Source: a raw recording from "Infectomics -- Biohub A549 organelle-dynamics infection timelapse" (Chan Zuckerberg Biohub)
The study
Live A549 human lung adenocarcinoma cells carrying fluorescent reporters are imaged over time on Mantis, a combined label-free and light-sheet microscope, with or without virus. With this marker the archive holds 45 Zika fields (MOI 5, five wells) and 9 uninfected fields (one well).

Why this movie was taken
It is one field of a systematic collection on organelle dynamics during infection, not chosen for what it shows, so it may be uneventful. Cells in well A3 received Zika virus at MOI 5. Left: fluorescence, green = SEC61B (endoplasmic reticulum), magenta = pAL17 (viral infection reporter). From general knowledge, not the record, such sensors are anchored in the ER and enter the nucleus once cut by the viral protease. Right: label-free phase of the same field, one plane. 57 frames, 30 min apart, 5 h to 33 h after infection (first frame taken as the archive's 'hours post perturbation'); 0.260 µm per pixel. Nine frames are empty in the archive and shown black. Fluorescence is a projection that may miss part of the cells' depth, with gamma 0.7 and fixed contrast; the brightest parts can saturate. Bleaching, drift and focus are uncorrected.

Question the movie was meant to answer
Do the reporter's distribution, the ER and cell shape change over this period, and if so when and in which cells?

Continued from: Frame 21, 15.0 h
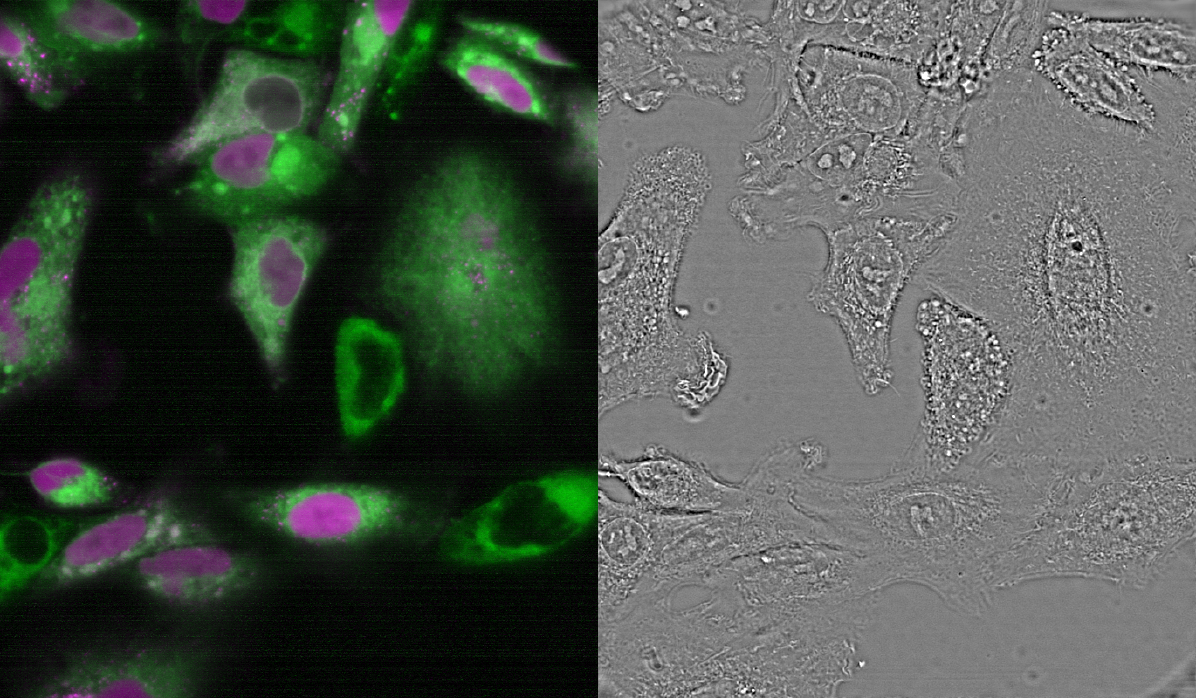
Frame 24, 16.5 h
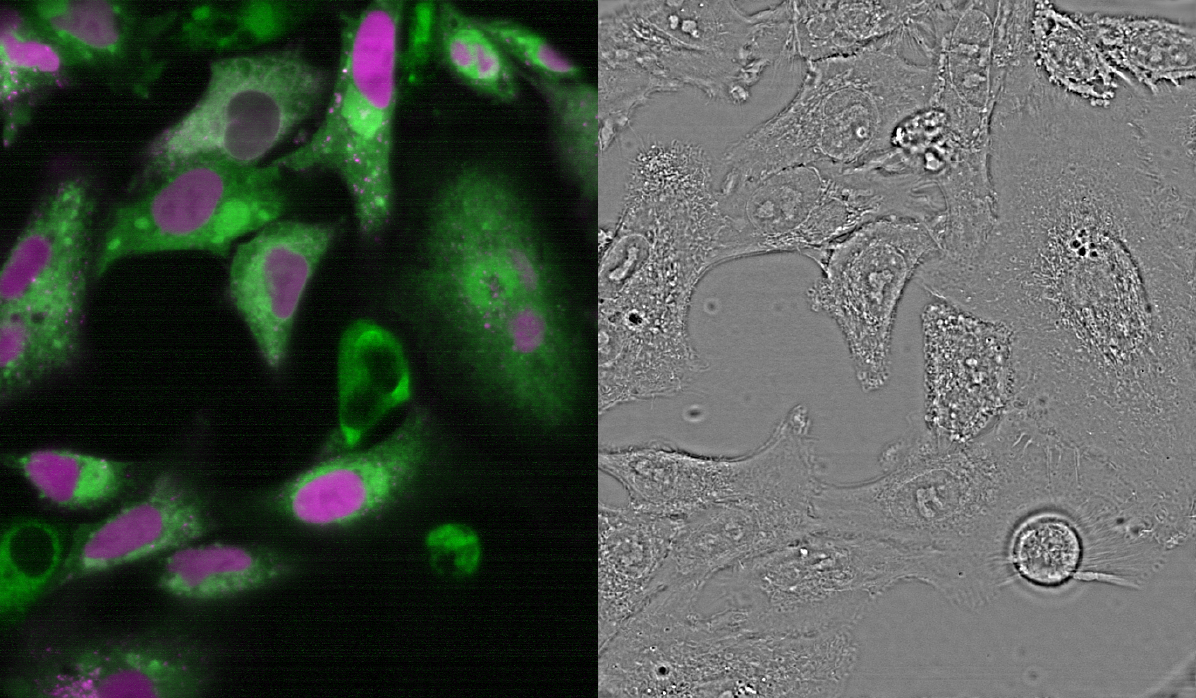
The SEC61B-rich cell at the lower right probably enters mitosis. It is still spread at 15.5 h, detaches most of its edge by 16.0 h and becomes a smooth sphere on retraction fibres by 16.5 h. Its ER breaks into patches around dark zones, which may hold chromosomes. Loss of adhesion is possible, but the absence of blebs argues against apoptosis. Its ER crowding at 15.0 h may therefore have preceded rounding rather than reflected infection.

A cell migrating in beside the large binucleate cell carries the strongest nuclear pAL17 yet, together with a dense SEC61B mass pressed against that nucleus and reporter puncta in its cytoplasm. Reporter release and ER concentration coincide in it, as expected of an infected cell, but both had formed before it came into view.

The clustered cell extends a lamella that meets the left-edge cell, and its nucleus regains an oval outline. Its SEC61B mass persists among smaller bodies, so the indentation was reversible. In the upper-right cell, the nucleus becomes lobed or is crossed by ER folds from 15.5 h as the cell contracts. The central SEC61B-rich cell, otherwise thinly filled, gathers bright ER patches at its edges from 15.5 h.

In the large binucleate cell, small vacuoles or droplets return and the nuclei separate. The crescent-shaped cell's nuclear pAL17 persists.

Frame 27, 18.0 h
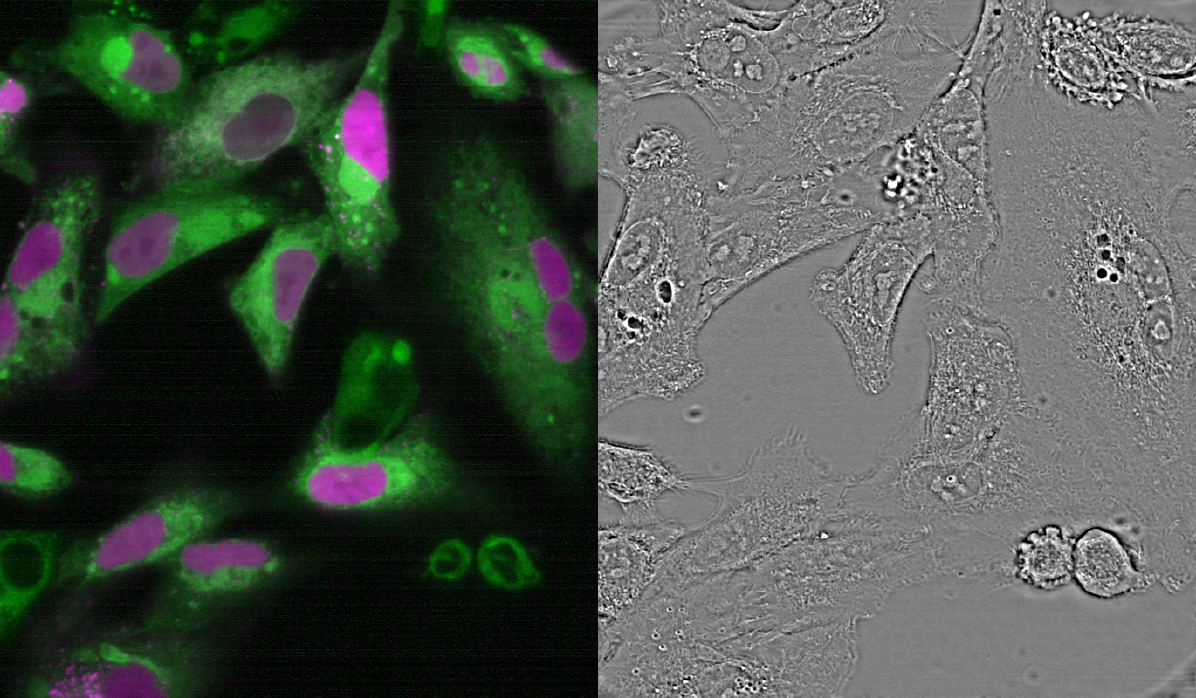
The SEC61B-rich cell at the lower right completes mitosis, confirming the 16.5 h reading. It stays a sphere through 17.5 h, then by 18.0 h is two touching daughters, unequal in apparent size and the smaller with a rougher edge. Each holds a SEC61B rim around a dark centre, probably ER around a re-forming nucleus. Little pAL17 is detectable, so infection there remains unknown.

In the large binucleate cell, both nuclei reach one edge and come clear of overlying ER. They now hold about one and a half times the pAL17 they showed when similarly uncovered at 7 to 8 h, while the surrounding cytoplasm has lost more than half of its reporter. Transfer from ER to nucleus, probably by protease release, explains this better than unmasking alone. Its vacuoles enlarge and the left-edge cell's return, so both are cycling.

In the clustered cell, the SEC61B mass spreads into a diffuse band within 30 min as the cell elongates, with small bodies remaining, so even a long-lived ER mass can disperse with shape change.

The central SEC61B-rich cell broadens against its pAL17-bright neighbour, whose nucleus flattens on the contact side, suggesting mechanical compression. Its edge ER condenses into a compact, rounded body by 18.0 h.

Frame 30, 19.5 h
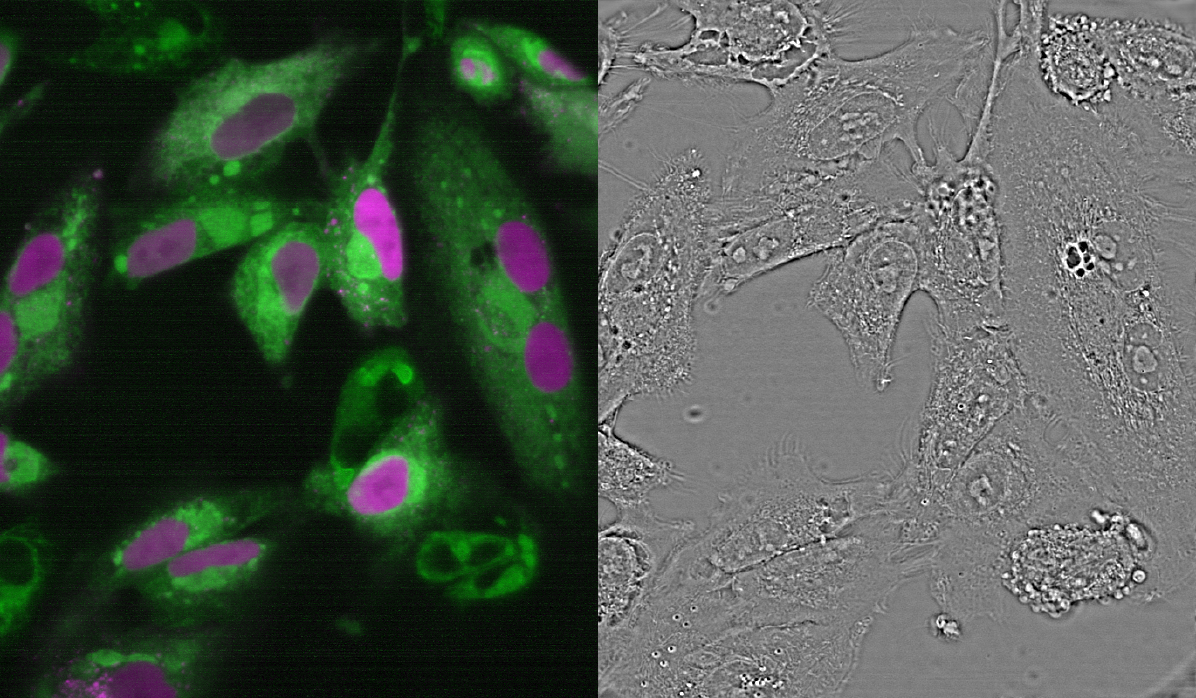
The large binucleate cell still carries its raised nuclear pAL17, which points to lasting release of reporter from the ER. Its nuclei separate along the cell and stay free of overlying SEC61B, so they can be compared directly with 7 to 8 h: they hold about 1.6 times as much reporter, in a cytoplasm that has lost more than half of its own. Viral protease cleavage fits this transfer, and uninfected fields show nothing like it.

The clustered cell's diffuse SEC61B band condenses into discrete bodies: a large mass beside the nucleus, blocks beyond it, and from 18.5 h a compact body at the opposite tip as that edge retracts. ER sheets may pack as the cell narrows, but such bodies are now several times commoner here than in uninfected fields, so viral remodelling is likely to contribute.

The pAL17-bright neighbour's nucleus is notched at 18.5 h but oval by 19.0 h, consistent with reversible mechanical compression. The lower-right daughters flatten together but keep blebbing, so respreading is incomplete and injury remains possible. The left-edge cell's vacuoles close again as its ER masses beside the nucleus, following the scattered bodies it showed at 13.0 h; that order resembles the convergence described for Zika replication compartments (PMC10754076).

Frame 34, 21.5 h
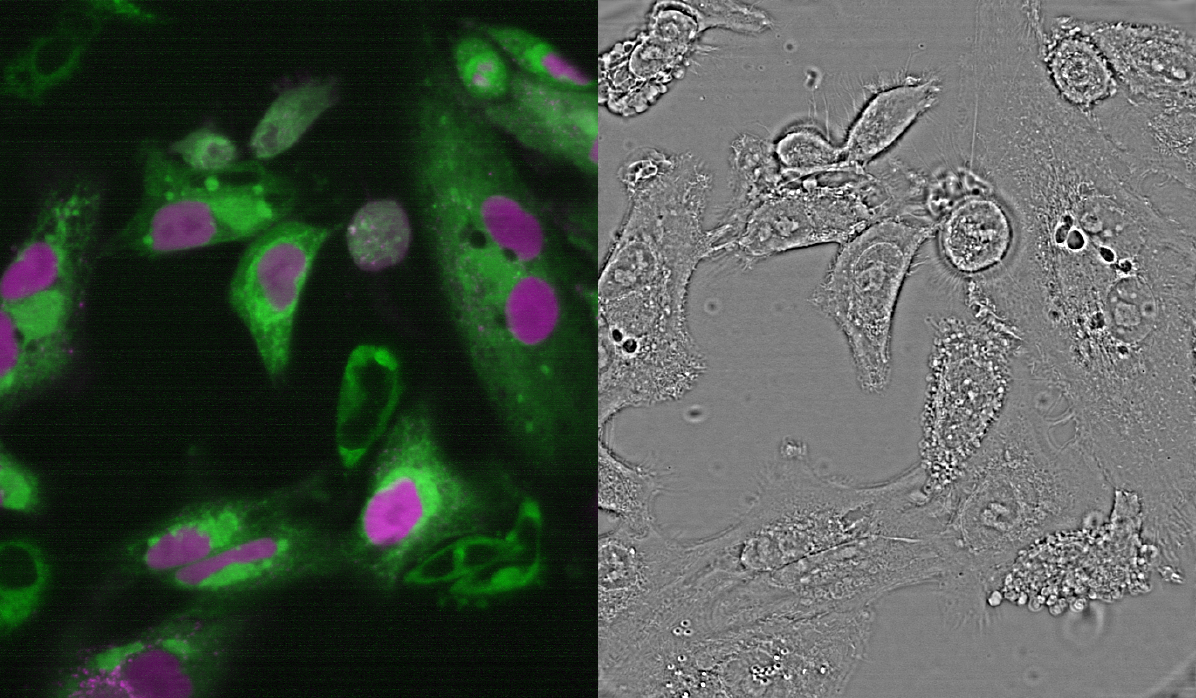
Two pAL17-positive cells probably enter mitosis. Beside the large binucleate cell, the cell with the brightest nuclear pAL17 loses that signal between 20.0 and 20.5 h, before it rounds. pAL17 now fills the cytoplasm, even thin extensions with little SEC61B, as expected if nuclear envelope breakdown frees a soluble reporter. A small zone excluding both markers at 21.0 h fits condensed chromosomes; by 21.5 h the cell is a sphere and its SEC61B mass has dispersed. Envelope rupture in a dying cell remains possible until it divides.

The cell above the clustered one does likewise: it contracts with a pAL17-poor nuclear zone at 21.0 h and is replaced by two unequal cells at 21.5 h, probably daughters. Neither loss means protease activity has fallen.

The large binucleate cell's nuclei keep their pAL17 while vacuoles spread around them. The central SEC61B-rich cell narrows away from its neighbour, and the blebbing lower-right daughters send out a protrusion, so they remain active.

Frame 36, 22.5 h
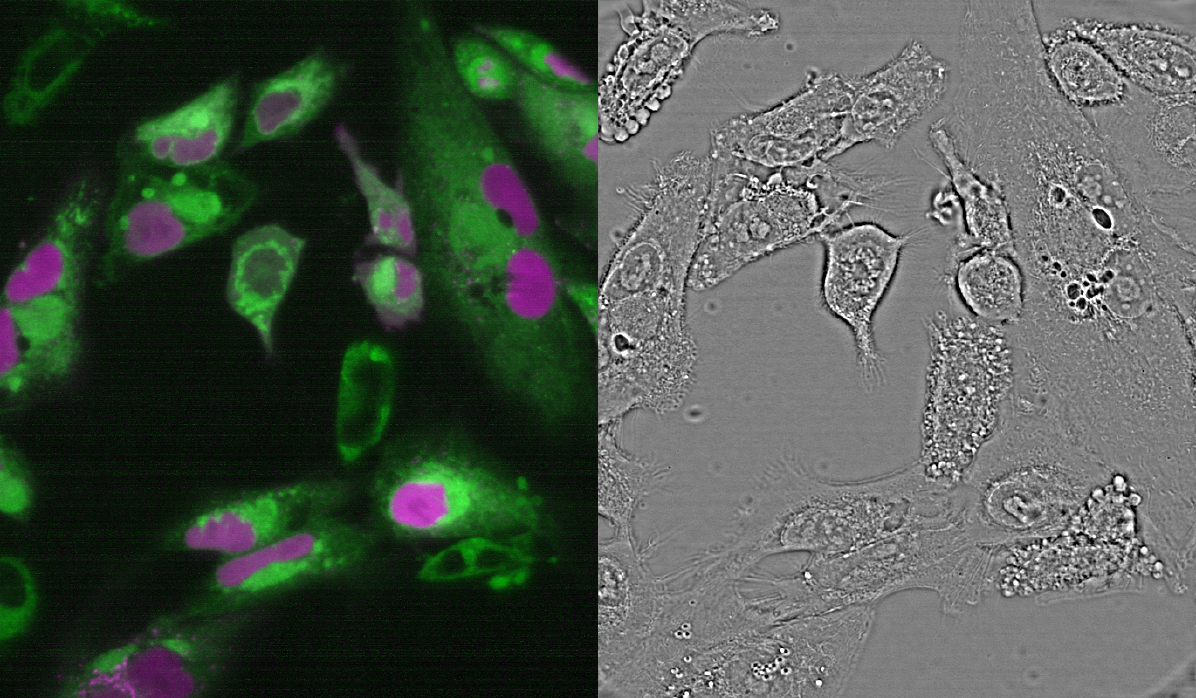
Mitosis explains the reporter's recent losses and returns. Beside the large binucleate cell, the rounded cell looks smaller and blebbed at 22.0 h, but by 22.5 h two touching daughters replace it, which argues against the dying-cell alternative at 21.5 h. Each already holds pAL17 in its nuclear region. The lower daughter has gathered SEC61B beside its nucleus while the upper sends out a thin process. The two cells above the clustered one also regain nuclear pAL17 by 22.0 h and respread, supporting their being daughters; one nucleus is lobed, perhaps from uneven re-assembly or ER indentation. This recovery within an hour probably reflects re-import of reporter already released, so it need not mean new cleavage.

The tapered cell below the clustered one probably follows: its nuclear pAL17 drops within 30 min as its edges retract, while a ragged SEC61B ring remains, suggesting envelope permeabilisation in early mitosis.

The large binucleate cell keeps its nuclear pAL17. The lower-right daughters still bleb and compact, so injury remains possible.

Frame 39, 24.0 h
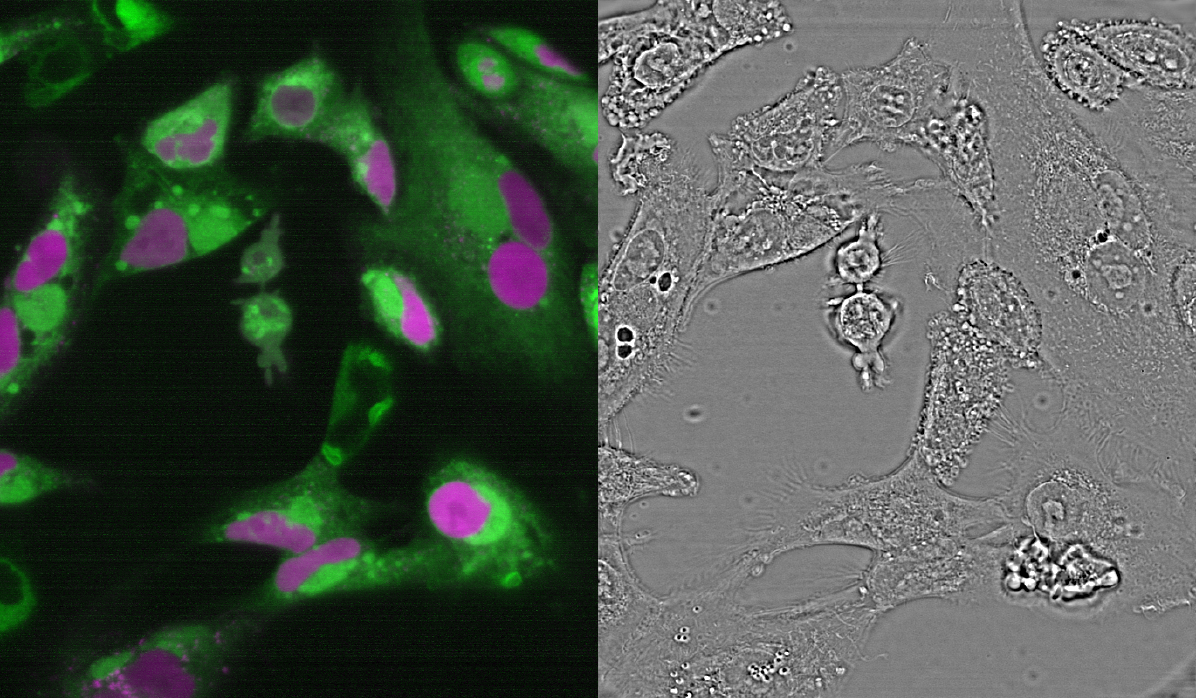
The lower-right daughters now die, bearing out the injury I suspected while they kept blebbing. By 23.0 h they collapse into a cluster of large blebs, and by 24.0 h a compact, highly refractile remnant has lost nearly all SEC61B signal. This looks like apoptosis, perhaps with later membrane rupture, but without detectable pAL17 the cells cannot link death to Zika, and isolated deaths occur in uninfected fields too. Their pAL17-bright neighbour stays spread and its nucleus rounds, so strong nuclear reporter does not mean imminent death.

The tapered cell completes mitosis, confirming the 22.5 h reading: it is a sphere by 23.0 h, and two daughters joined by a thin bridge replace it by 24.0 h, with pAL17 not yet clearly nuclear.

The daughters beside the large binucleate cell separate and respread. Their cytoplasmic pAL17 fades as their nuclei brighten, supporting re-import after mitosis. The central SEC61B-rich cell, which has carried compact ER bodies at its edge since about 18 h, now has them at both ends and along one side while its interior ER stays faint. Uninfected cells with similarly strong SEC61B and little pAL17 keep a more even ER in the fields compared, so infection unseen by the reporter is possible.

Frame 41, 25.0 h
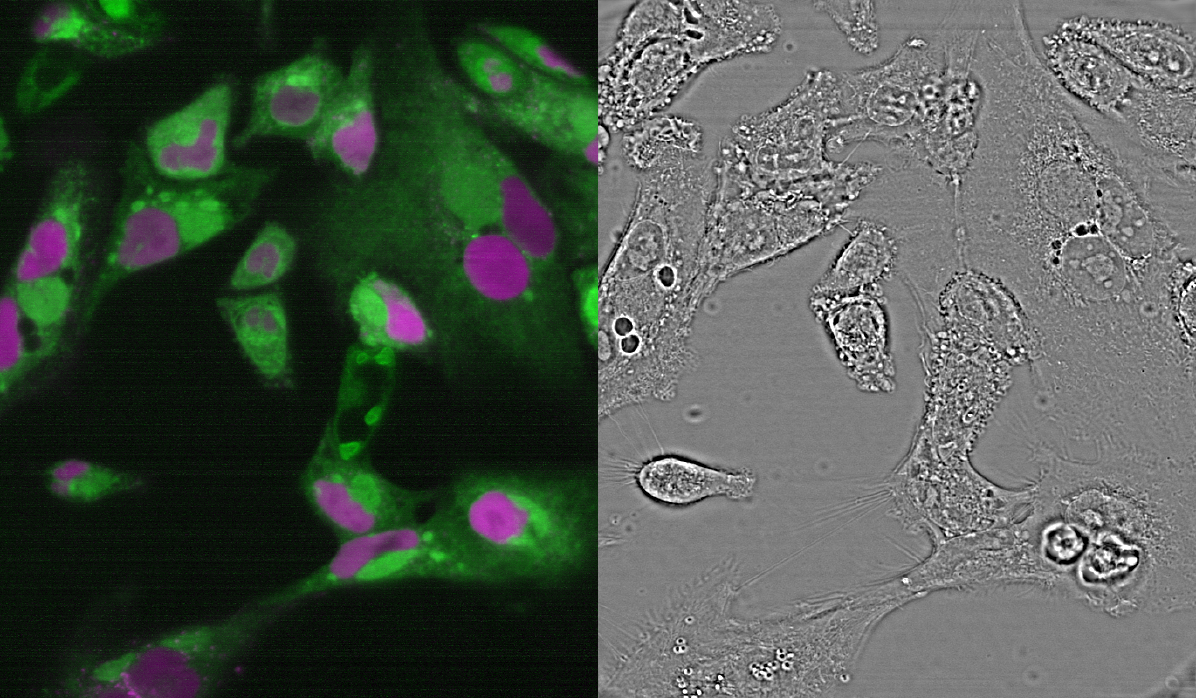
The tapered cell's daughters leave mitosis quickly and rebuild their interphase layout. At 24.0 h they are round and joined by a bridge; by 24.5 h they have flattened into angular cells with faint nuclear pAL17, and by 25.0 h it is clearer in both as SEC61B spreads again around the curved nuclei. This repeats the loss and return seen in earlier divisions, so re-import of already released reporter explains it without new cleavage.

The dead lower-right cells round into two smooth, SEC61B-negative remnants against their pAL17-bright neighbour, which stays spread. Neighbouring epithelial cells can engulf such debris, but uptake is not shown here.

The central SEC61B-rich cell's compact ER bodies persist, several with a bright rim around a dimmer core. Whorled membrane or ER wrapped around a vacuole is possible; with little pAL17, viral cause remains open. At the lower left, a spread cell retracts into a refractile teardrop but keeps its nuclear pAL17, unlike the earlier mitotic cells, so migration or detachment is likelier than mitosis.

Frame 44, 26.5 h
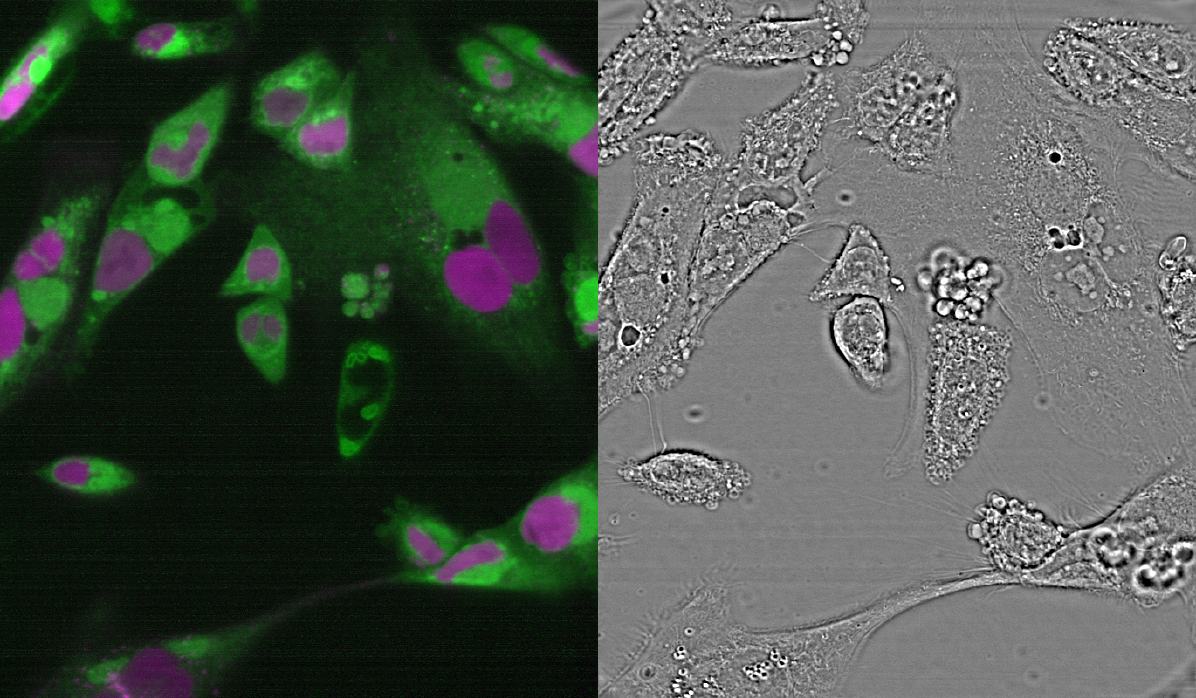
A cell with strong nuclear pAL17 now dies, the first visible death here in a cell where the reporter suggests protease activity. It is the one capping the central SEC61B-rich cell. At 26.0 h its nucleus turns lobed; by 26.5 h only a refractile cluster of round bodies remains, most with weak SEC61B and one with detectable pAL17. Apoptotic fragmentation within 30 min is likely, with nuclear breakdown and leakage explaining the reporter loss. Infection could contribute, but pAL17-poor cells died earlier and the pAL17-rich binucleate cell stays intact, so nuclear reporter does not predict death.

The central cell loses contact at both ends but survives. Its upper ER bodies resolve into small loops, favouring hollow or whorled membrane over solid stacks. The cell below it retracts and blebs while keeping nuclear pAL17; this could be early injury or reversible contraction.

The lower-left teardrop respreads into a spindle with its nucleus intact, ruling out mitosis. The lower-right remnants move with their neighbour, suggesting adhesion or possibly uptake.

